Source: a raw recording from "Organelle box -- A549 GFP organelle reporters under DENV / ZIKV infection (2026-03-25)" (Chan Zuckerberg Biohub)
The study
Live A549 human lung adenocarcinoma cells, each well carrying one GFP-tagged organelle marker, were imaged in 3D every 6 hours on a spinning-disk confocal under four conditions: two uninfected replicate wells, Dengue virus and Zika virus.

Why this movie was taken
It is one uninfected control field (well A3) among 29 fields with this marker, a baseline for the infected wells; it was not chosen for any event. Left panel: GFP-tagged ACTB, a marker for the actin cytoskeleton, as a maximum projection that may not span the cells' whole depth, shown reduced in size with gamma 0.7; the brightest parts can saturate. Right panel: label-free phase reconstructed from brightfield, one plane of the same field. There is no nuclear, membrane or infection channel. Scale 0.353 µm per pixel. Only 4 frames, at 0, 6, 12 and 18 h after the first; filming began a few hours after virus was added to the infected wells. Cells can move, divide or detach unseen between frames. Bleaching, drift and focus are uncorrected, and fields of one well may overlap.

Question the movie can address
What do the number, shape and arrangement of uninfected cells, and their ACTB signal, look like at each of the four time points?

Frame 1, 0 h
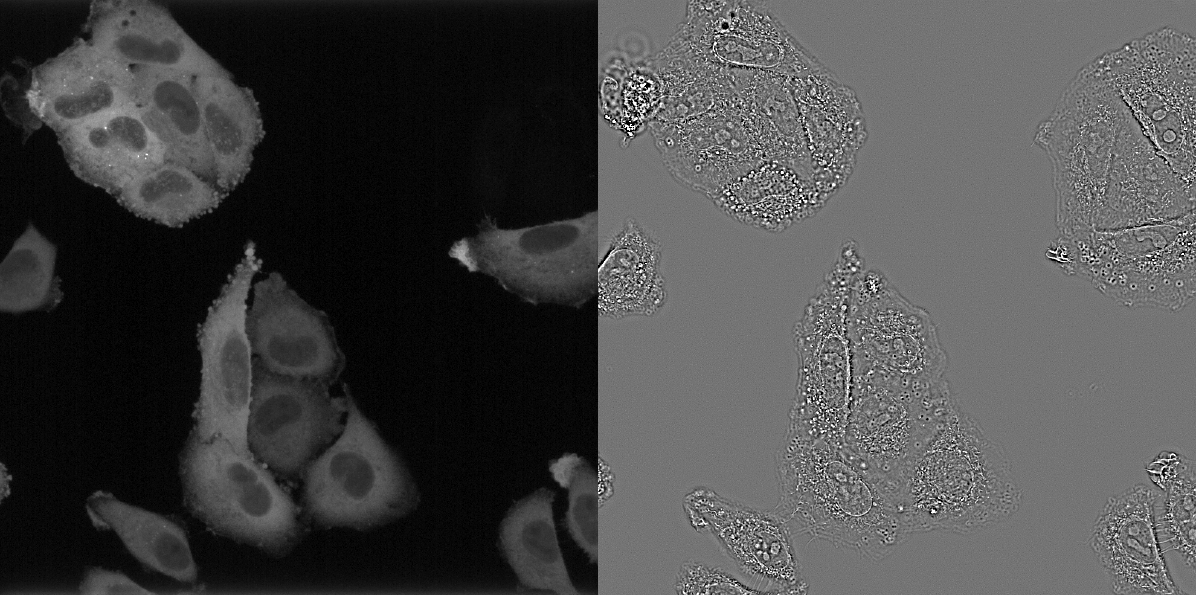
These are uninfected A549 cells, epithelial-type lung carcinoma cells that crawl, divide and gather into adherent islands. Their β-actin cycles between soluble monomers and filaments; the filaments push out the free edge, support the cortex and brace cell-cell contacts. This well supplies the baseline of growth, movement and actin organisation against which Dengue- and Zika-infected cells can be judged.

The culture is sparse and mostly spread. One island of about six nuclei lies above another of about five, with single cells and pairs around them and plenty of open substrate. ACTB fills the cytoplasm and is lower in the nuclei, with no obvious stress fibres. That suggests a large soluble pool, although a projection could blur fine filaments, and in other work GFP-actin enters some filament types poorly. Small rounded protrusions stud the free margins, and ACTB concentrates at a few tips, probably as blebs or ruffles where the cortex is being remodelled.

Expression varies between neighbours: phase shows a further island in which only one cell has clear ACTB signal, so GFP alone undercounts cells. One cell has a small nucleus-like body beside its main nucleus, possibly a micronucleus or lobe. A rounded, granular, ACTB-poor cell beside the upper island may be dying.

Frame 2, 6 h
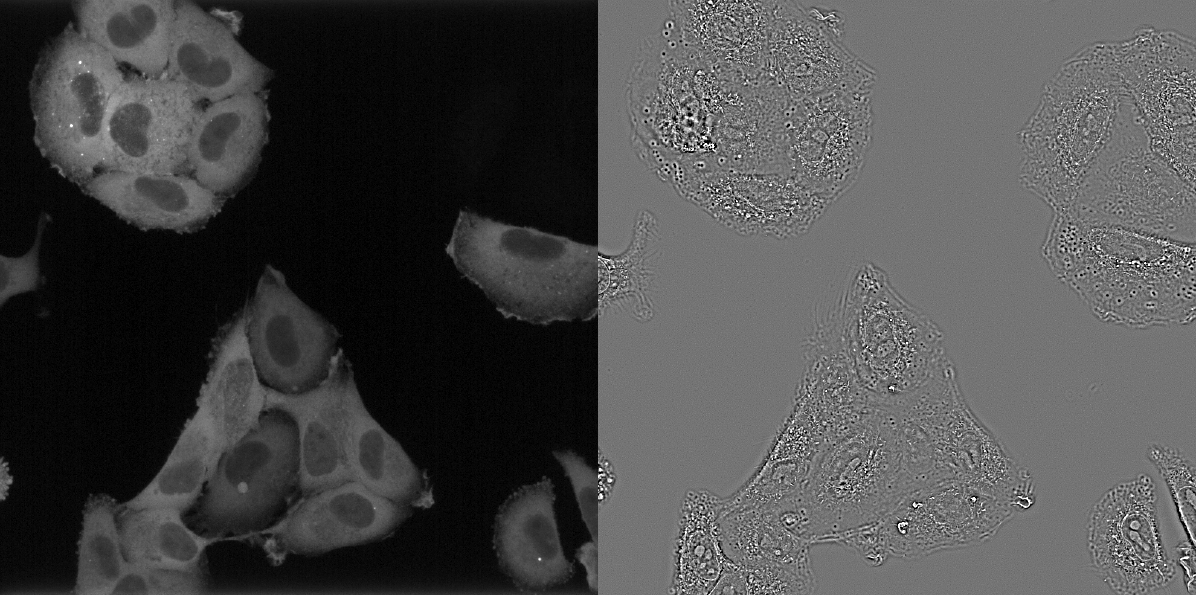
The cells crawled, spread, made new contacts and probably divided, as expected of healthy, subconfluent A549; the area they cover rose from about 46% to 52% of the field. The lower island grew from about five nuclei to seven and now touches a group of about three at its lower-left edge, where only two separate cells were seen. Division would explain the extra nuclei, but no mitosis was caught and cells may have migrated in. The two ACTB-rich neighbours along the left flank could simply be the two brightest cells of 0 h; the clearer gain is on the right flank, where three cells of similar ACTB level lie where one was.

The elongated cell has lost its beaded, ACTB-rich tip and much of its blebbing, while fine fibres trail from its edge, probably left by retraction. In the right-hand island the ACTB-positive cell has likewise replaced a folded, ruffle-like tip with a broad, smooth-edged front, so protrusions are turned over within hours. Thin ACTB-containing strands now border concave edges, suggesting tension. A dim central cell holds, or lies beneath, a round ACTB-rich body of unknown origin.

The upper island still has six nuclei, rearranged. The suspected dying cell is no longer beside it; a similar granular mass now overlies the adjacent cell, perhaps as engulfed or attached remains.

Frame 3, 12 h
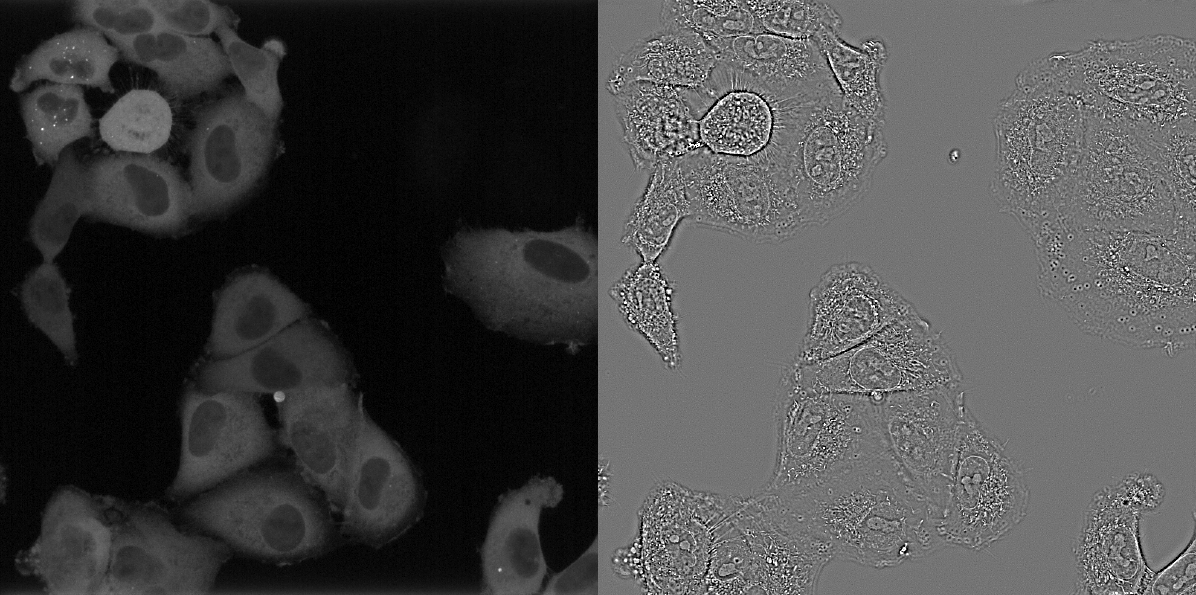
Division is now directly supported: one cell in the upper island has rounded up, almost certainly in mitosis. ACTB fills it without a clear nuclear shadow, as expected once the nuclear envelope breaks down. A small darker band may be the chromosomes, but a fainter dark patch lies opposite it, so metaphase and anaphase cannot be told apart. The cell's thickness probably explains much of its brightness. Fine retraction fibres still anchor it to the ground it occupied. In other cells such fibres have been credited with helping orient the spindle, although one study found spindle movements indifferent to them (PMC7521479).

The single cell with ACTB puncta has apparently given way to two smaller, punctate neighbours, probably daughters. The granular mass still lies over one of them, so it moves with its host cell, as engulfed or firmly attached remains would. A dim pair joined by a narrow neck below the island may also be sisters, or cells that crawled in and met. The island has loosened while gaining cells.

The lower island has six nuclei, from seven, and the lower-left group shows only two clearly, so cells also leave, change groups or cross the border. If the round ACTB-rich body is the same one, it now sits at a junction between cells, making an internal inclusion less likely.

Median ACTB signal fell by about a quarter, but unevenly between cells, and a field in another control well hardly dimmed. A focus difference is therefore at least as likely as bleaching or actin loss.

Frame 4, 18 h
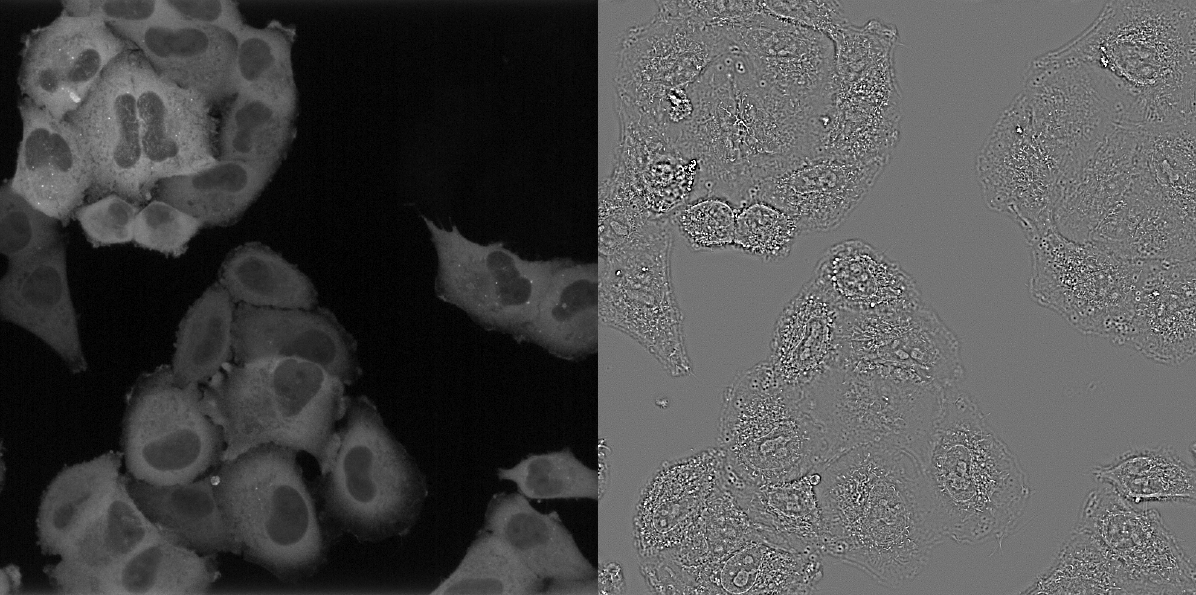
The culture keeps proliferating, with cells now covering about 70% of the field against 60% six hours ago, and the rounded cell has left mitosis with an uncertain outcome. Near its old position lies a large, flat territory with similarly strong ACTB signal and two long, mirror-image nuclei, each about the size of a neighbour's interphase nucleus. A short dark seam runs along the midline from the upper ends of the nuclei, visible in ACTB and phase, but no complete border can be followed. Two closely apposed, overlapping sisters therefore fit about as well as a binucleate cell left by failed or regressed cytokinesis; fusion is less likely but not excluded.

Just below, two small, compact, ACTB-rich cells share a short contact and have nuclei less than half that size, like recent daughters. Their compactness suggests a later, unseen division. However, the other cells of this island seen at 12 h seem to have counterparts here, so the rounded cell is the only evident parent for either pair. It could have made the compact one, and some cell must have entered or escaped notice.

The lower island now has about eight nuclei, up from six, and has closed against the lower-left group. Two compact cells at its tip may be sisters. The dim pair has replaced its narrow neck with broad contact. In the right-hand island two neighbouring nuclei now lie in ACTB-positive cytoplasm where one was visible, by division or entry across the border.

The granular mass still overlies one punctate cell, so any clearance is slow. ACTB signal is higher again in many cells, so bleaching alone does not explain the earlier dimming.

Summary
Uninfected A549 cells grow as adherent islands. Actin drives their edges, braces contacts and, in mitosis, rounds and then divides the cell. At 0 h the culture was sparse, with islands of about six and five nuclei and some blebbed or ruffled margins. By 6 h the lower island had seven nuclei and touched the lower-left group, strands bordering its concave edges suggested tension, and a beaded tip and a ruffled one had been lost. A suspected dying cell beside the upper island had been replaced by a granular mass over its neighbour, which stayed with the punctate cells to 18 h. At 12 h a cell in the upper island had rounded, almost certainly in mitosis, held by retraction fibres; two punctate neighbours were probably daughters of one cell. The lower island had six nuclei, so cells also changed groups or left. At 18 h two mirror-image nuclei, in one flat cell or two apposed sisters, lay near the mitotic site, with two compact probable sisters just below. The lower island had about eight nuclei and lay broadly against the lower-left group. Crawling and division both probably contributed to island growth, but six-hour gaps hide their shares.

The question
Partly answered. All four frames show mostly spread, adherent cells whose ACTB is diffuse, lower in nuclei and variable between cells, without clear stress fibres. Cell cover in phase, which includes ACTB-poor cells, rises from about 46% to 52%, 60% and 70% of the field. Number rises overall: the upper group grows from six nuclei to roughly ten or more, most clearly at 12 and 18 h, while the lower goes from five to seven, six and eight. Arrangement shifts from separate groups toward larger, touching ones. Rounding is clearest at 12 h. Median ACTB signal falls by about a quarter at 12 h and recovers at 18 h; a field in another control well shows hardly any such dip, so focus may explain it better than biology. Exact counts, lineages and actin amounts remain unresolved because cells cross the borders, some lack visible ACTB, and nuclei and membranes are unlabelled.

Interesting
1. The paired nuclei at 18 h could mean failed cytokinesis, giving a tetraploid cell, and nearby cells show lobed or accessory nuclear bodies from 0 h onward. A short seam on the midline makes two apposed sisters about equally likely, so confidence in one binucleate cell is low to moderate. Test: image every few minutes with histone and membrane markers, and measure DNA content.

2. ACTB puncta recur in upper-island cells in every frame, including both probable daughters at 12 h, and appear in some cells of other groups. They could be endosome-associated actin, aggregates or autofluorescent lysosomes, perhaps shared out at division. They were present before the granular mass overlay these cells, so engulfed remains are unlikely to be their only source. Recurrence is clear; identity and inheritance are uncertain. Test: phalloidin and lysosome co-staining, unlabelled controls, and tracking.

3. In the right-hand island most cells lack visible ACTB, while one bright cell at 0–12 h becomes two adjacent nuclei in ACTB-positive cytoplasm, probably two cells, at 18 h. This could be division of a stably expressing cell among silenced or untagged neighbours; entry from outside the field is possible. Moderate-to-low confidence. Test: lineage tracking, single-cell genotyping and total actin staining.

